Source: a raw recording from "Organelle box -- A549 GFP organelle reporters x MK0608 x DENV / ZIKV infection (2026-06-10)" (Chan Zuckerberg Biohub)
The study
Live human lung adenocarcinoma cells (A549), carrying one GFP organelle marker and one mCherry virus reporter per well, are filmed with or without dengue or Zika virus, and with MK-0608, an inhibitor of viral genome replication, or its solvent DMSO.

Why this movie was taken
It is one of 16 fields of Zika virus with 30 uM MK-0608; the comparison arms are Zika with DMSO and uninfected cells with either treatment. Fields of a well may overlap and are not independent replicates. Top left: GFP-TOMM20 (mitochondrial outer membrane). Top right: label-free phase, one plane. Bottom left: mCherry pAL17, a Zika translocation sensor; from general knowledge, such sensors are anchored in the endoplasmic reticulum and enter the nucleus once cut by the viral protease. Bottom right: merge, GFP green, mCherry magenta. Spinning-disk confocal; 0.352 µm per pixel. Four frames, at 0, 6, 12 and 18 h after the first; filming began a few hours after virus was added, dose not given. GFP is a maximum projection that may miss part of the cells' depth. Gamma is 0.7, bright parts can saturate, and bleaching, drift and focus are uncorrected. Cells may move, divide or detach unseen between frames.

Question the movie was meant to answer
With virus and inhibitor both present, do the sensor's location, the mitochondria or the cells change over 18 h, and how?

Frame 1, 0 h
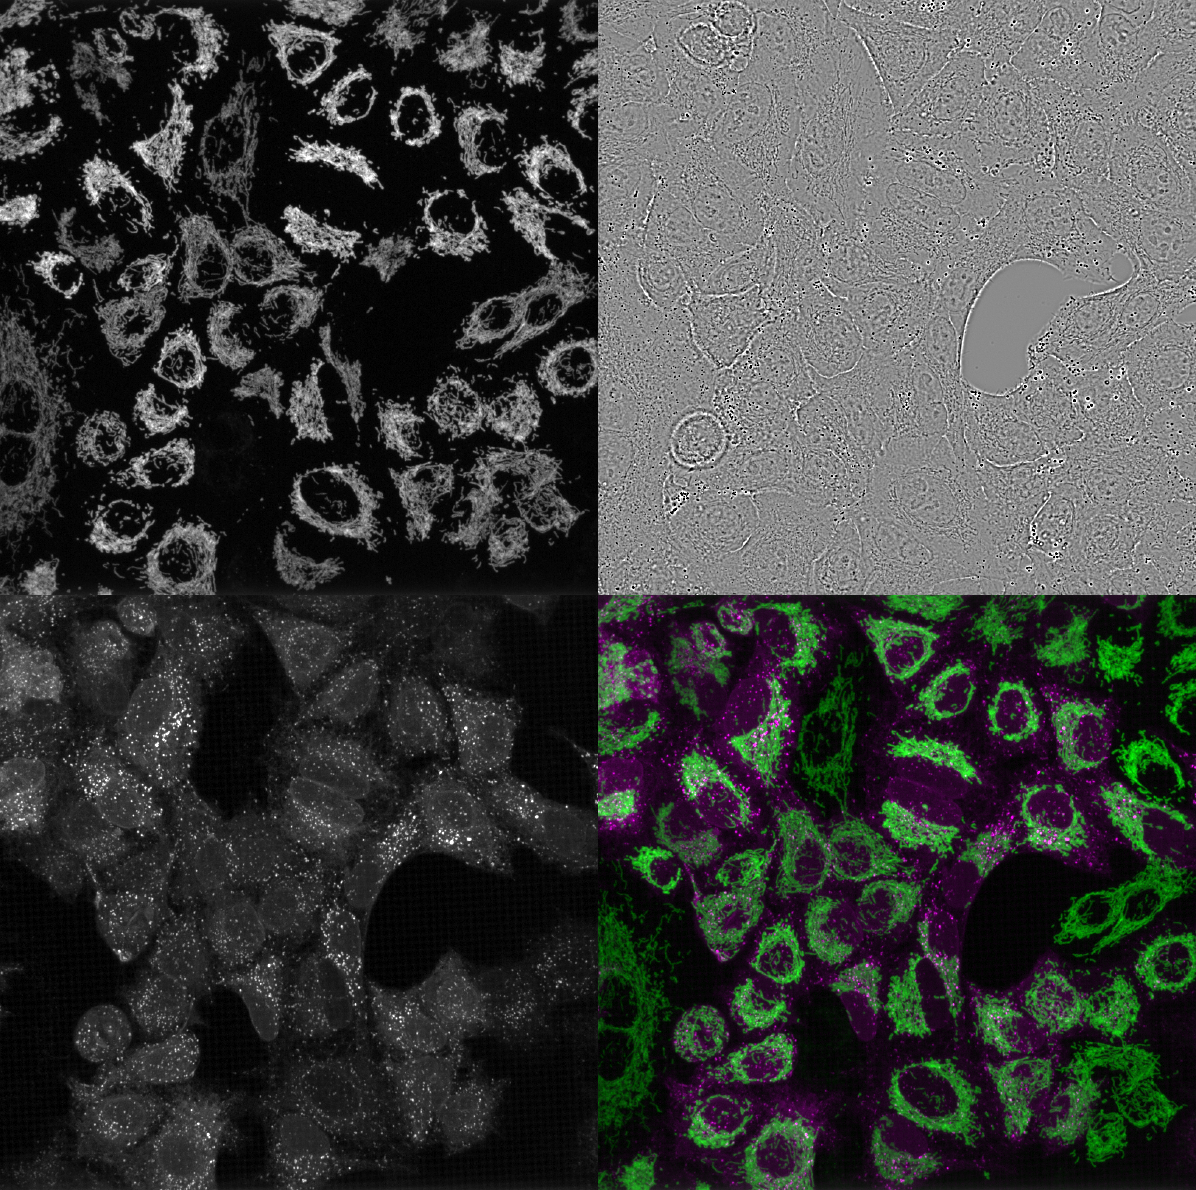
These A549 lung epithelial cells are possible hosts for Zika virus, which is translated at the endoplasmic reticulum into one polyprotein that its NS2B-NS3 protease helps cut. That protease should also free the sensor's mCherry to enter the nucleus, as shown for a similar ER-tethered Zika reporter (PMC5850402). MK-0608, a nucleoside analogue, is known to stop the viral polymerase copying RNA, so incoming genomes could still be translated but should yield little protease. The experiment asks whether the sensor then stays out of the nucleus and the mitochondria and cells stay healthy.

A few hours after virus was added, most cells look intact: they lie flat in a nearly confluent sheet with an open gap, and TOMM20 outlines dense, mostly tubular mitochondria wrapped around nuclei or gathered to one side, with no widespread fragmentation. One cell at lower left and two touching cells at the top are rounded, so they may be dividing or loosening their attachment. Sensor level varies between cells, and some, including a large spread cell with long mitochondria and apparently two nuclei, show almost none. Where present, it is a faint haze with bright cytoplasmic specks, probably mCherry collected in lysosomes; uninfected fields show the same specks, so they do not mark infection. Some nuclei are about as bright as their cytoplasm, but no widespread, strong nuclear accumulation is evident. That faint nuclear signal is the baseline, and cannot by itself show who is infected.

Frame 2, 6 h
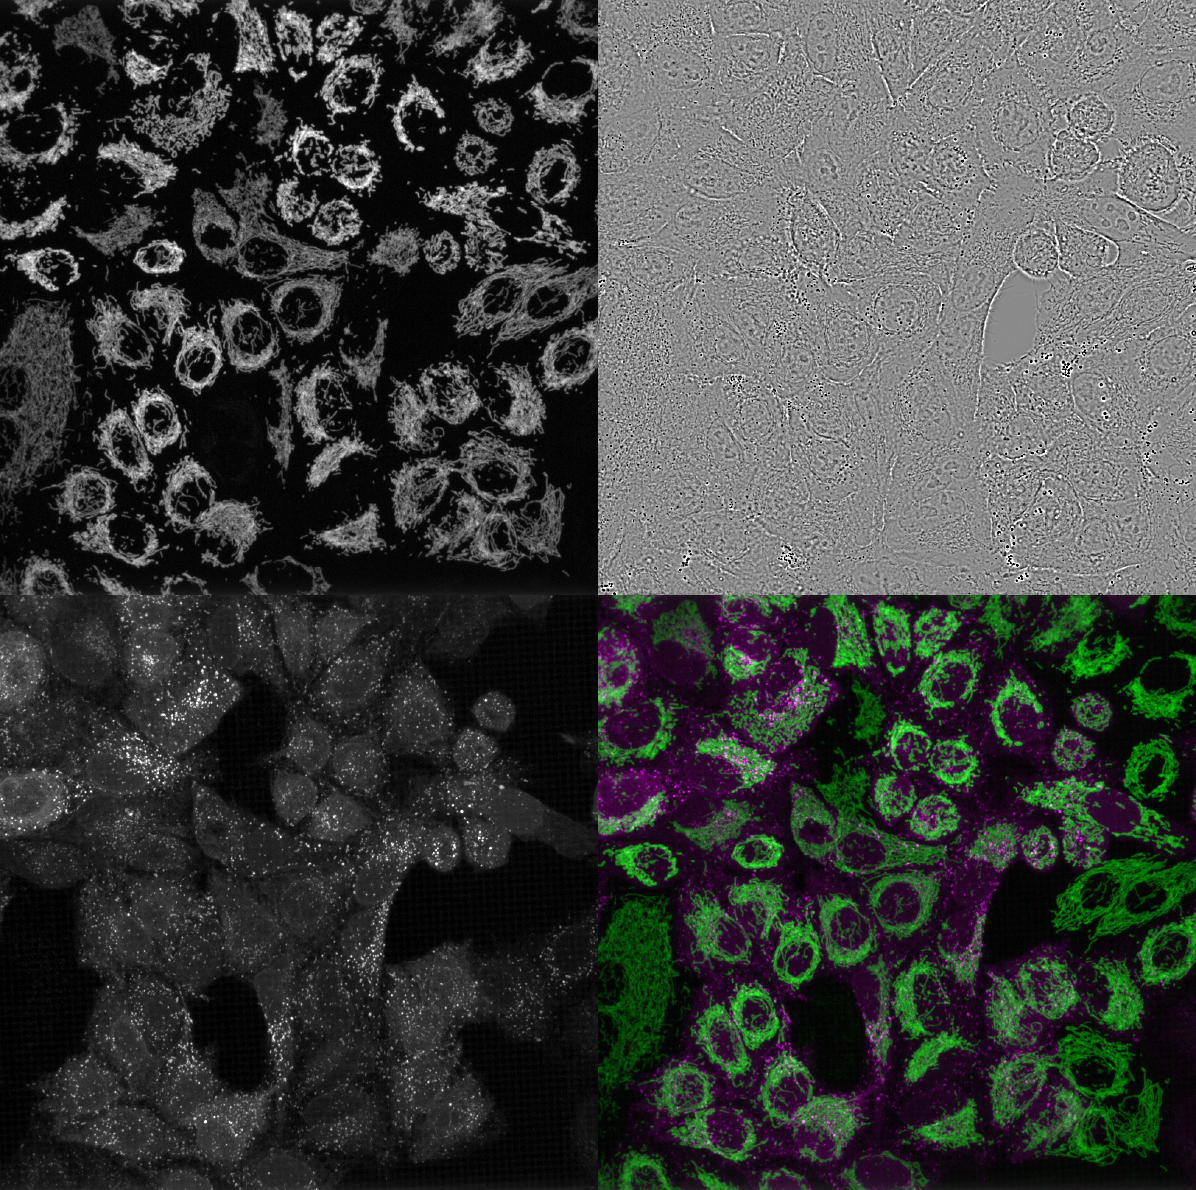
The cells are still moving and probably dividing, with little sign of viral damage. Neighbours have spread or migrated into the open gap, shrinking it to about a third of its former area (roughly 820 to 260 µm²). The rounded cell at lower left is gone from its place, where two flat cells now lie side by side; they may be its daughters. Above the gap, a cluster of four small cells with matching marker levels lies where two elongated neighbours lay before, and two pairs of small rounded cells sit by the gap where larger cells lay. This suggests recent divisions, although they fell between frames and some rounding could be loosened attachment.

TOMM20 still outlines mainly tubular mitochondria around nuclei, including in the small cells, so there is no widespread fragmentation. The sensor remains a haze with cytoplasmic specks. A sensor-rich cell at the left edge has a bright cytoplasmic ring around a darker nucleus, so its mCherry is still mostly held outside, and no clear wave of nuclear entry has appeared. This cannot yet be credited to MK-0608: in two vehicle-treated infected fields at the same time, only a few nuclei have clearly filled, so it may simply be too early to see the drug act.

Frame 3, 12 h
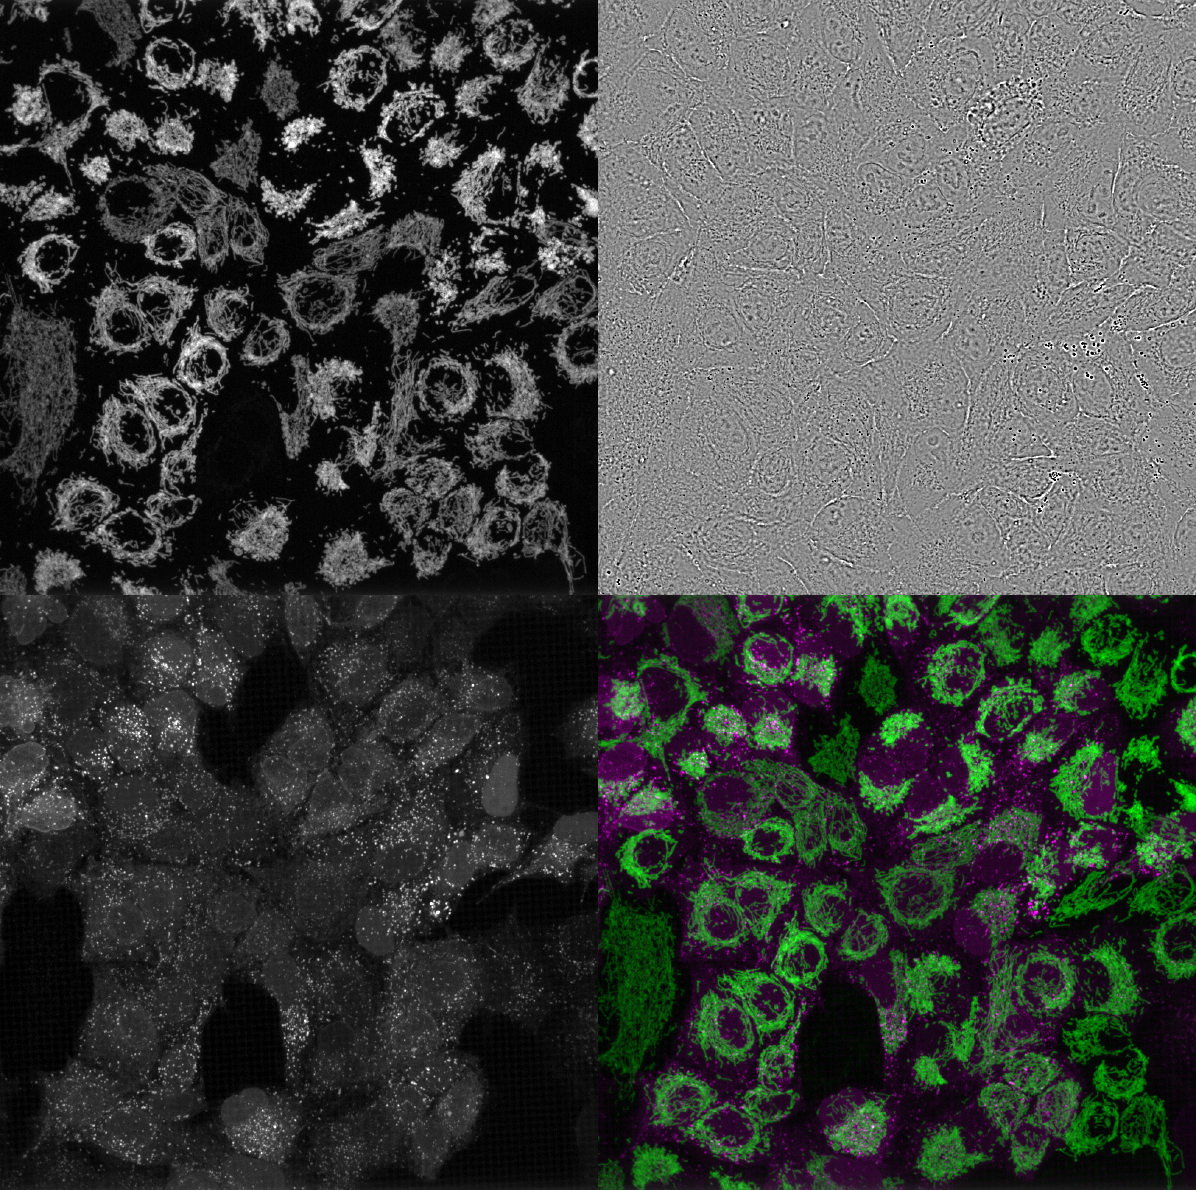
A few cells now appear to contain active Zika protease despite MK-0608. One nucleus at the right and one beside the former gap have become smooth ovals about twice as bright in sensor as their surroundings, as expected when mCherry is cut free of the ER. Smooth nuclei at the top edge and near the bottom look similar but are less certain. Sensor-rich cells at the left edge stay bright throughout, as at 0 h, so they are not evidence of new cleavage. Nuclei this distinct are almost absent from uninfected fields with or without the drug, which points to virus. By one conservative count they number 17 in each of two vehicle-treated infected fields at this time, against 1 here and 5 in a sister field, so the drug seems to be holding protease activity back, though not abolishing it. Inhibition may be incomplete, or translation of incoming genomes may suffice.

Some of these cells have mitochondria drawn into a compact clump or crescent beside the nucleus. Zika replication sites are known to gather on one side of the nucleus in A549 cells (PMC13288479) and might displace them, but uninfected cells show the same crescents. A few cells at the right now have short, rounded mitochondria, suggesting local stress or fission, although A549 cells can form swollen mitochondria in ordinary culture (PMC7993880). Most others, including cells with little sensor, which cannot report infection, keep tubular networks. The sheet has closed its gap, with no widespread cell loss.

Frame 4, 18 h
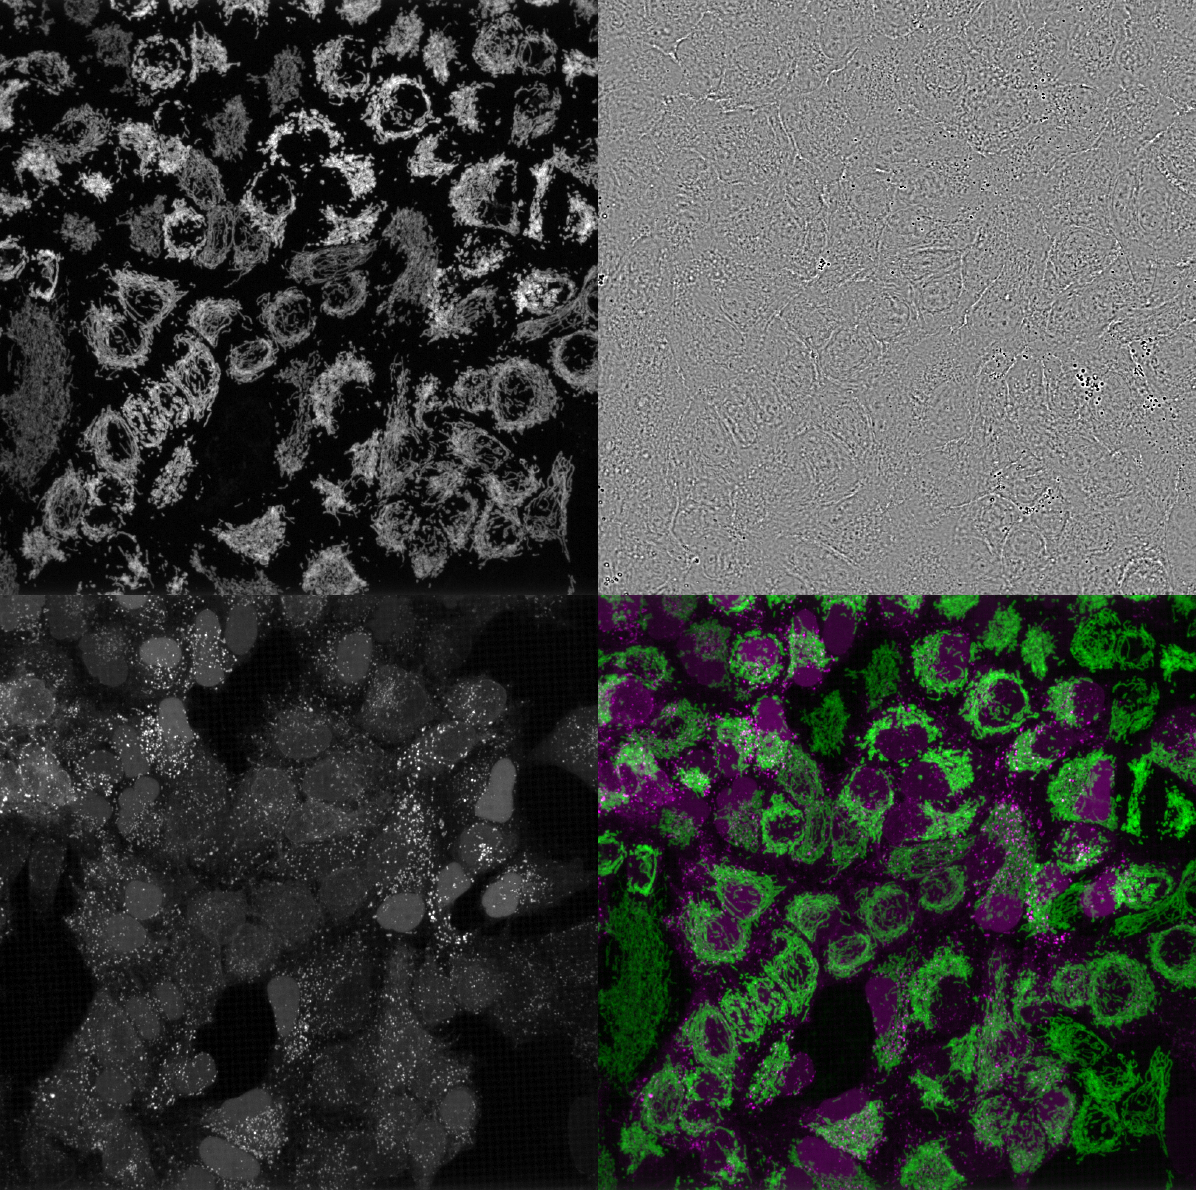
Zika protease activity has probably now reached more cells despite MK-0608. Sensor-bright, smooth oval nuclei have become more numerous and stand out more from their cytoplasm, especially along the top, in a group at the right, and beside the sensor-poor cell in the lower middle. Nuclei already bright at 12 h have gone on filling: those at the right and beside the former gap rise from about two to three times their surroundings, so cleaved mCherry keeps accumulating. Vehicle-treated infected fields already held many such nuclei six hours ago, and uninfected fields still show none, so the drug appears to delay the protease signal rather than prevent it. Late signal could mean replication escaping the drug, or a small pool of protease from incoming genomes slowly cutting the sensor; many nuclei still resemble their haze, so the response is uneven.

Several sensor-bright nuclei sit beside a compact mitochondrial mass, as in the cell near the bottom, but so do nuclei in uninfected cells. Short, rounded mitochondria persist at the right and short rods now appear at lower left, in part beside sensor-bright nuclei, which fits local fission in infected cells without proving it. Most cells keep tubular networks, and the sheet remains attached and confluent. Vehicle-treated infected fields by now contain several rounded, blebbing cells and more short mitochondria. Over 18 h, therefore, the sensor shifted clearly while mitochondria and attachment changed little, much as in uninfected cells; with so few fields per arm, the drug's benefit is likely but not firmly measured.

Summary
Zika protease, translated from the viral genome at the ER, should cut the sensor and free mCherry to enter the nucleus. MK-0608 blocks genome copying, so it should limit protease without preventing translation of incoming RNA. At 0 h, A549 cells formed a nearly confluent sheet with mainly tubular mitochondria, and the sensor was a faint haze with cytoplasmic specks, which uninfected cells also show. By 6 h, cells had shrunk the gap to about a third, and small cells in pairs and a cluster of four suggested recent divisions; the sensor had barely changed. By 12 h, the gap had closed and a few nuclei, clearest at the right and beside the former gap, were about twice as bright as their surroundings. By 18 h, those nuclei had filled further and more stood out, mainly along the top, at the right and in the lower middle, so protease activity probably appeared late and unevenly. Some of these cells held mitochondria in a compact mass beside the nucleus, and a few cells showed short mitochondria, but most networks stayed tubular and the sheet stayed attached.

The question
The sensor's location changed: nuclear signal was ambiguous at 0 and 6 h, clear in a few cells at 12 h and more frequent at 18 h. Comparison fields give this meaning. By one conservative count, distinct bright nuclei numbered 1 here and 5 in a sister field at 12 h, then 8 and 21 at 18 h. Two vehicle-treated infected fields had 17 each at 12 h, then 20 and 24; uninfected fields had none or one at every time. The shift therefore most likely depends on virus, and MK-0608 seems to delay it by some hours rather than abolish it. Mitochondria changed only locally, with short, rounded forms at the right at 12 and 18 h and short rods at lower left at 18 h. Cells moved, probably divided and closed the gap without widespread loss, whereas vehicle-treated infected fields held several rounded, blebbing cells at 18 h. These are few fields from one well per arm with unequal cell numbers, so the size of the benefit stays uncertain. Sensor-poor cells cannot report, and six-hour gaps hide the order of events.

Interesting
1. Nuclear-sensor cells rise sharply between 12 and 18 h under drug, about six hours later than with vehicle. Either replication slowly escapes the inhibitor, or a little protease from incoming genomes cuts the sensor until enough mCherry accumulates. I cannot choose between them. Viral RNA counts per cell over time, a higher drug dose and a replication-dead genome would separate these.

2. Several cells with bright nuclei keep mitochondria massed on one side or shortened, as at the right and bottom at 18 h. Zika replication sites are known to cluster on one side of the nucleus in A549 cells (PMC13288479) and might displace them, but uninfected cells show similar crescents and A549 cells can form swollen mitochondria in ordinary culture (PMC7993880), so confidence is low. Scoring mitochondrial asymmetry and length against nuclear sensor in all arms, with NS3 and ER co-staining, would test it.

3. A very large cell at the left edge, with dense mitochondria, almost no sensor and apparently two nuclei, stays in place through all four frames while smaller cells rearrange. It may be polyploid or senescent; its persistence is fairly clear, its state a guess. DNA content, p21 and EdU staining would test that, and viral RNA staining would show whether such cells are infected unseen by the sensor.

